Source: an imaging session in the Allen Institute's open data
# A twitch of the body excites deep visual cortex and quiets the layers above

A mouse sitting on a running wheel is seldom perfectly still. Every so often this one shifted, turning the wheel by a millimetre or two, and its pupil widened. Most of these slight movements divided its visual cortex by depth. About a third of the deep neurons joined a brief volley that began just before the wheel moved. Neurons above them then lost more than a third of their activity for about two seconds, without losing track of what was on the screen.

The session was designed to ask whether visual cortex notices a broken sequence of images. It gave little sign of that. It shows much more clearly how the state of the body is distributed across cortical layers. All measurements below come from one session in one mouse. Other people's results are attributed, and the mechanisms are proposals.

## The circuit and the experiment

Primary visual cortex (V1) receives signals from the eye through the thalamus, chiefly in layer 4. Layers 2 and 3 lie above it and pass signals to other cortical areas, including the neighbouring lateromedial area (LM). Layer 5 lies below and also sends output to the midbrain and brainstem. All these layers receive news about movement and arousal as well as vision.

In this Allen Institute OpenScope session, a two-photon microscope followed 1,981 neurons for 74 minutes in a 101-day-old male mouse. It sampled four depths in each of V1 and LM about 9.5 times a second. The calcium indicator, jGCaMP8s, was targeted to cell bodies and expressed without regard to neuron type, so excitatory and inhibitory cells are mixed.

The 1,267 cells called "upper" here lay at 70, 200 and 288 µm in V1 and at 60 and 180 µm in LM, probably in layers 2 to 4. The 714 "deep" cells lay at 400 µm in V1 and at 312 and 400 µm in LM, probably mostly in layer 5. This division was drawn after seeing the responses, but anatomy supports it. Near 300 µm, V1 held small, packed cell bodies about 13 µm across, whereas LM already held large ones of about 17 µm.

The mouse had no task. For 28 minutes it watched a cycle of drifting gratings at 90°, 45°, 0° and 45°, followed by grey, each step lasting 0.27 s. In 140 of 1,248 cycles the third step was replaced. It also saw gratings in random order, at irregular intervals or with a prerecorded drift, small patches and a synthetic film of zebra-like patterns. It walked slowly for 17% of the session and rested, well clear of any movement, for 56%.

The cells were visual in the ordinary way. Stimulus-specific signals appeared within 0.1 s, and 85% of cells distinguished among grating directions, though only about half of those nearest the surface did. Strong firing was sparse. An "event" here is a calcium transient at least five times the noise, probably a short burst of spikes. A typical event doubled the cell's fluorescence and lasted 0.22 s at half height. The median cell produced four a minute, and the busiest tenth of cells produced 28% of them. Only about 4% of cells had an event during any one grating.

## A twitch divides the cortex by depth

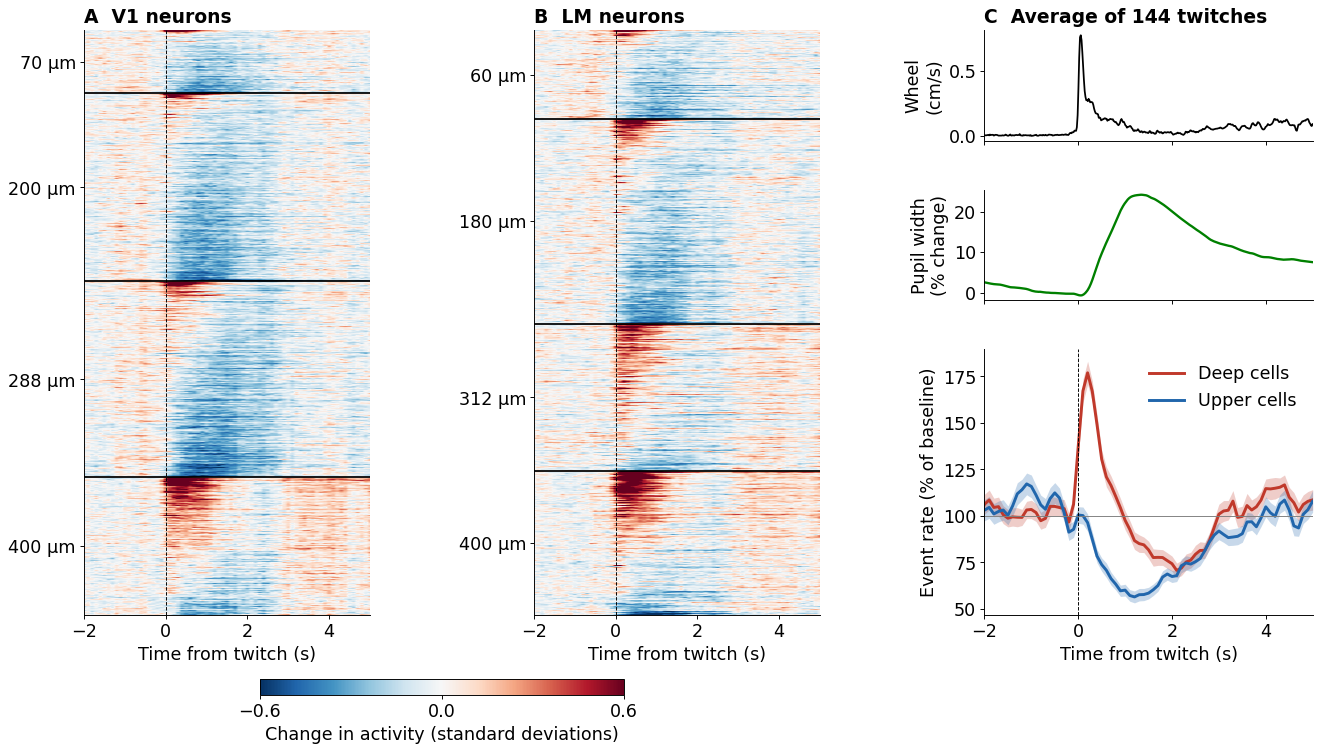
The mouse made 144 small movements after at least four seconds of stillness. The median twitch lasted 0.3 s and moved the wheel 1.6 mm. The pupil widened after every one, by 24% on average, peaking at 1.3 s. In panels A and B each row is a neuron, ordered using half of the twitches and displayed using the other half.

Among upper cells, 52% were reliably suppressed and only 6% excited. Among deep cells the balance reversed, with 35% excited and 14% suppressed. Randomly chosen resting moments gave such effects in fewer than 1% of cells.

Deep cells raised their event rate by 61% in the first half second, and those at 400 µm doubled it. Upper cells lost 38% of their events between 0.5 and 2 s, and those nearest the surface lost half. Each change was visible in about 85% of single twitches. The opposition was temporary: by two seconds the deep cells had also fallen a quarter below baseline, and both groups recovered after about three.

The size of the deep volley depended on the screen. Deep event rates rose by 77% amid frequent full-screen gratings, but by only 14% when the screen was mostly grey. The gap remained for twitches of similar size, and was still more than twofold when smaller transients were counted.

Movement can corrupt imaging, but it is an unlikely explanation here. Upper cells mainly lost their peaks of fluorescence, with little change in the floor, which argues against dimming by blood vessels. The split survived full subtraction of the surrounding tissue's glow, and it was present when the eye barely moved. No cell appeared to be counted at two depths.

The split is unexpected. A large earlier survey found that fidgets affect about 47% of excitatory neurons, in much the same proportions in every layer (Ramadan and colleagues, eNeuro, 2022). That study identified fidgets on video and pooled separate recordings. Here all depths experienced the same movements, which may make a difference easier to see. The movements or cell populations may also differ.

## Deep cells lead the movement, but only just

The excited deep cells began to rise about 0.1 s before the wheel turned, and were halfway to their peak as it started. The fluorescence of upper cells fell halfway to its minimum 0.55 s after the start, at about the same time as the pupil was half dilated. A lead of one imaging frame does not make visual cortex the origin of the movement, since muscles tense before a wheel turns. It would fit a copy of the motor command arriving from elsewhere.

The cortex gave almost no earlier warning. About a second before a movement, deep cells were no more active than after equally long stretches of stillness that did not end in one. The most superficial cells were 11% more active, which picked out a coming movement only 56% of the time, against 50% by chance.

One tempting mechanism is that the deep volley itself shuts down the upper layers. In auditory cortex, activating layer 5 suppresses superficial cells (Onodera and Kato, Nature Communications, 2022). The order of events fits, but their sizes do not. Larger deep volleys were followed by slightly less suppression (rank correlation 0.23 with the activity that remained). The smallest third of twitches suppressed upper cells as much as the largest third, by 38% and 40%. And 82 pupil dilations with no detectable wheel movement suppressed upper cells almost as much as twitches did, with only a fleeting deep response.

My guess is that two signals arrive together. A fast, movement-related input excites deep cells, most effectively when vision is already driving them. A slower arousal signal quiets the upper layers, perhaps through inhibitory neurons.

## Walking turns the split into a lasting gradient

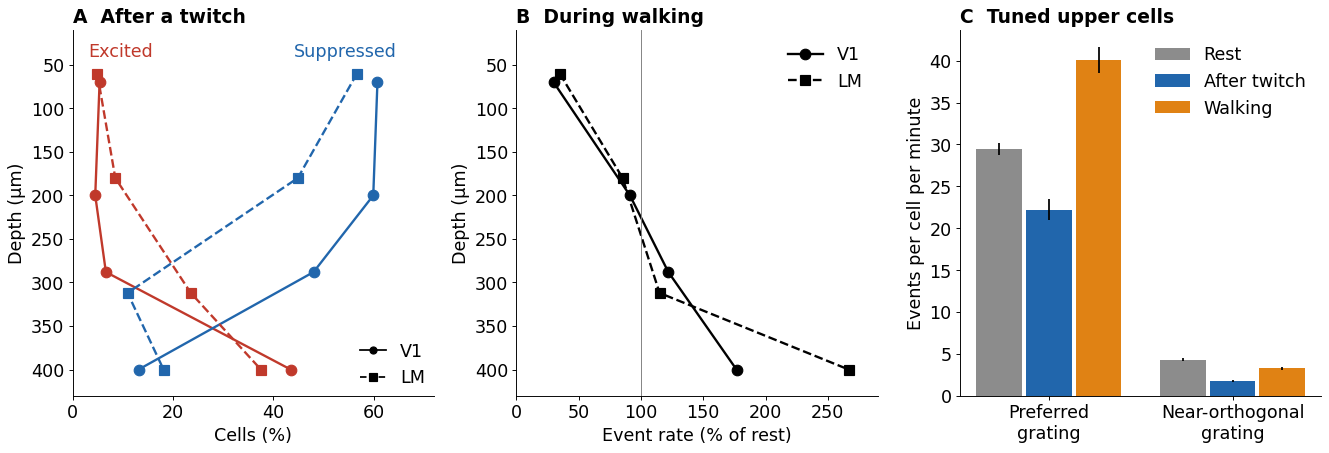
Walking favoured the same cells as twitching did: the two patterns correlated at 0.76 across neurons. Its effect shifted steadily from suppression to excitation with depth (panel B; panel A shows twitches for comparison). During the repeating sequence, cells at 60 to 70 µm fell to 30–35% of their resting event rate. Cells near 200 µm stayed at 85–91%, and those near 300 µm gained about a fifth in both areas. Cells at 400 µm rose to 177% in V1 and 267% in LM. The two blocks of separate, randomly ordered gratings showed the same contrast between top and bottom.

Locomotion is often said to boost visual cortex. In this mouse the sign of the answer depended on the depth examined, and during the sequence the top of the cortex lost two thirds of its large events. Acetylcholine is a plausible contributor to the deep half of this gradient. Cholinergic axons in visual cortex signal locomotion, and stimulating them enhances responses in layer 5 but not in layers 2 and 3 (Yogesh and Keller, eLife, 2024). That result does not explain the suppression at the top.

## Quieted cells keep their visual message

Upper cells did not lose all kinds of activity equally (panel C above). After a twitch, their event rate during their preferred grating fell by a quarter, from 29 to 22 a minute. During gratings at roughly right angles to it, the rate fell by 60%, from 4.3 to 1.7. The ratio between the two therefore rose from about 7 to 13. The repeating sequence showed the same asymmetry, with losses of 17% and 44%.

The population remained about as informative. A hundred upper cells identified which of 14 directions had been shown on 75% of held-out trials at rest and on 76% of the few dozen that followed a twitch. Walking did more. It raised the preferred response to 40 events a minute, kept the background low and lifted accuracy to 88%.

Rich visual input seemed to protect the upper layers. Twitches removed 54% of their events when the screen was mostly grey, 42% during full-screen gratings and only 17% during the film, although pupil dilations were also smaller then. The largest dilation of the session, a single occasion that coincided with a new stimulus, brought no quieting at all. When the film first appeared, the pupil doubled in width, and upper cells briefly more than doubled their event rate.

The likely reading is that a twitch removes much of the weak or internally generated firing, while most strong visual drive still gets through. A modest rise in inhibition, acting on cells with a firing threshold, would be enough.

## At rest, a grating briefly interrupts the cortex

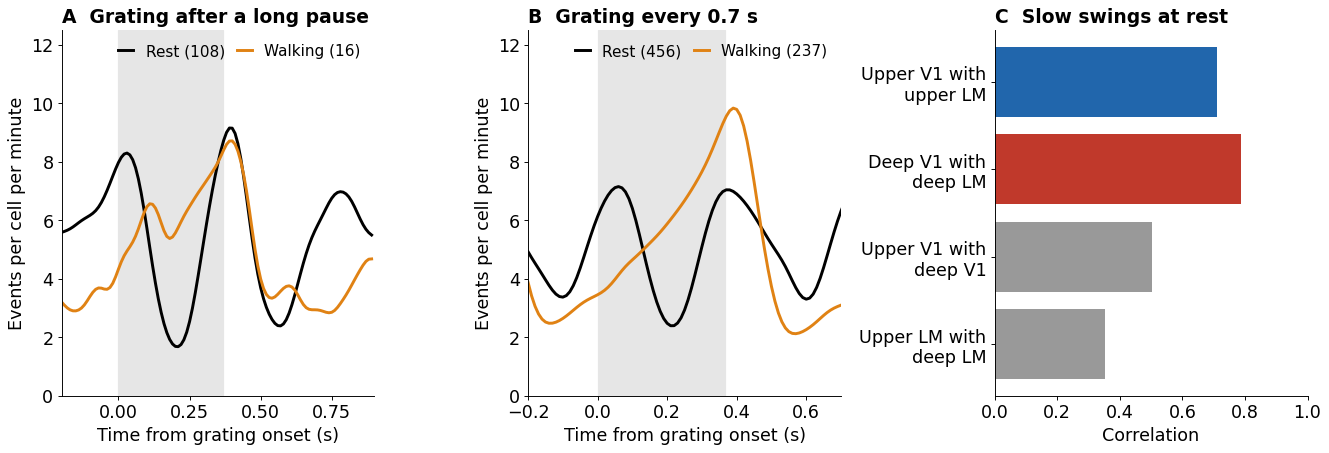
The resting cortex was busy even in front of a grey screen, at about 6.4 events per cell per minute, and a grating interrupted that activity. When one appeared after a pause of at least 0.75 s (panel A, where shading marks the grating and brackets give trial counts), the rate showed a small peak and then fell to 1.7 at 0.21 s. Eighty percent of cells were dimmer at that moment than at onset, and the trough reached every depth in both areas. Activity rebounded to 9 events a minute at 0.4 s, so the total number of events hardly changed. Even cells that preferred the grating gave most of their response only after the trough.

During walking this trough all but disappeared, and activity climbed from a lower baseline. The larger set of regularly spaced gratings confirms this (panel B). Population activity dropped after onset on 70% of resting trials and 13% of walking trials. The same image could thus lower or raise cortical activity at the same latency, according to what the animal was doing. The second trough probably marks the end of the grating, since a similar dip came 0.2 s after the screen turned grey in the sequence.

A wave of inhibition, or a pause in thalamic input, followed by a rebound would produce the resting shape. Visual stimuli are known to evoke 3–5 Hz voltage oscillations that reduce the responsiveness of mouse V1 neurons (Einstein and colleagues, Journal of Neuroscience, 2017). The first trough may be the start of such an oscillation. The imaging was too slow to establish that, and those oscillations were reported at both high and low arousal.

## Slow swings at rest partly follow the same division

Some of the division by depth persisted between movements. At rest, activity swelled and faded over several seconds, and during the sequence these swings were shared more across areas than across depths (panel C above). Upper V1 correlated with upper LM at 0.71, and deep V1 with deep LM at 0.79. Upper and deep cells of the same area, at most a third of a millimetre apart in depth, correlated at only 0.50 in V1 and 0.35 in LM.

This is a tendency with limits. Over the remainder of the session the first two correlations held, but those across depths rose to 0.65 and 0.60. In several blocks upper V1 followed deep V1 as closely as it followed upper LM. Allowing for pupil size also narrowed the gap, and for deep cells it appeared in total fluorescence but not in large events alone. Faster fluctuations, above 1.5 Hz, ignored the division. They were shared by all four groups and were more than twice as large at rest as during walking.

Individual pairs of neurons were only loosely tied, with a mean correlation of 0.035 at rest. Pairs with similar grating preferences correlated twice as strongly as pairs with opposite ones, 0.056 against 0.027. The upper and deep groups are therefore broad, weak coalitions. They may reflect inputs that spread across both areas but end in particular layers.

## The broken sequence draws little extra response

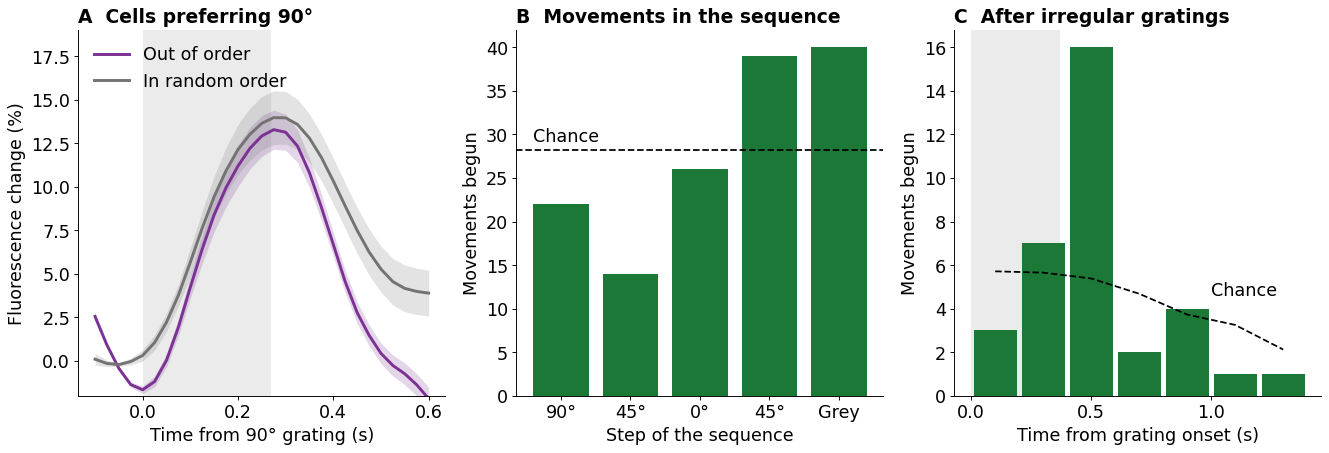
When a 90° grating replaced the expected 0° one, 19% of cells responded more than they usually did at that step. Ordinary tuning accounts for most of this. The 182 cells that strongly preferred 90° brightened by 10.9% when it came out of order, and by 12.3% when it came in a random stream with no order to violate (panel A). The ratio was 0.88, with a 95% interval of 0.68 to 1.16. Across all cells, about 5% favoured the violation and 5% favoured the random stream. A modest surprise signal could have been missed, since the random stream came later, when the mouse was stiller, and each of the 35 violations repeated a grating seen half a second earlier.

Omitting the third grating lowered population activity, as the scheduled grey step did. Only 0.6–1.8% of cells, depending on the measure, responded more to the omission than to both the scheduled grey and the usual grating. That is close to chance. Cells preferring the missing grating did not fill it in, giving a tenth or less of their normal response.

A replacement intended to halt the grating excited 21% of LM cells and 10% of V1 cells, but this cannot be read as surprise. Its recorded settings describe a screen without stripes, and the pupil constricted by 3% after it, so it was probably a flash of light. Within this half hour of passive viewing, the cells mostly reported what was on the screen. A prediction signal might need days of experience, or a sequence that matters to the animal.

## The screen influences when the mouse moves

Violations did not startle the mouse. A movement followed 8% of them, against 11% of normal cycles. Yet the timing of its movements was biased by the ordinary stimuli. Of 141 movements begun during the sequence, 56% started in the last two of the five steps, where chance would place 40% (panel B; p = 0.001). For the smallest movements the share was 66%. The bias was equally strong in the earlier and later halves.

With irregularly spaced gratings, 16 of 34 movements began 0.4 to 0.6 s after a grating appeared, against about five expected (panel C). Since the mouse could not anticipate these gratings, it was probably reacting to their appearance or to their end. The delay was not a general rule. In the sequence, movements were rarest about 0.4 s after the gratings resumed, and gratings repeated every 0.7 s produced no detectable locking. The stimuli may nudge the timing of a movement that was nearly due.

This locking does not explain the split between layers, which remained when twitches were compared with still moments at the same point in the cycle. It does suggest that vision can reach these neurons by two routes. One runs directly from the eye within a tenth of a second. The other, used only occasionally, would run through the animal's own small movements, arrive about half a second or more later, and have opposite effects at the top and the bottom of the imaged cortex.

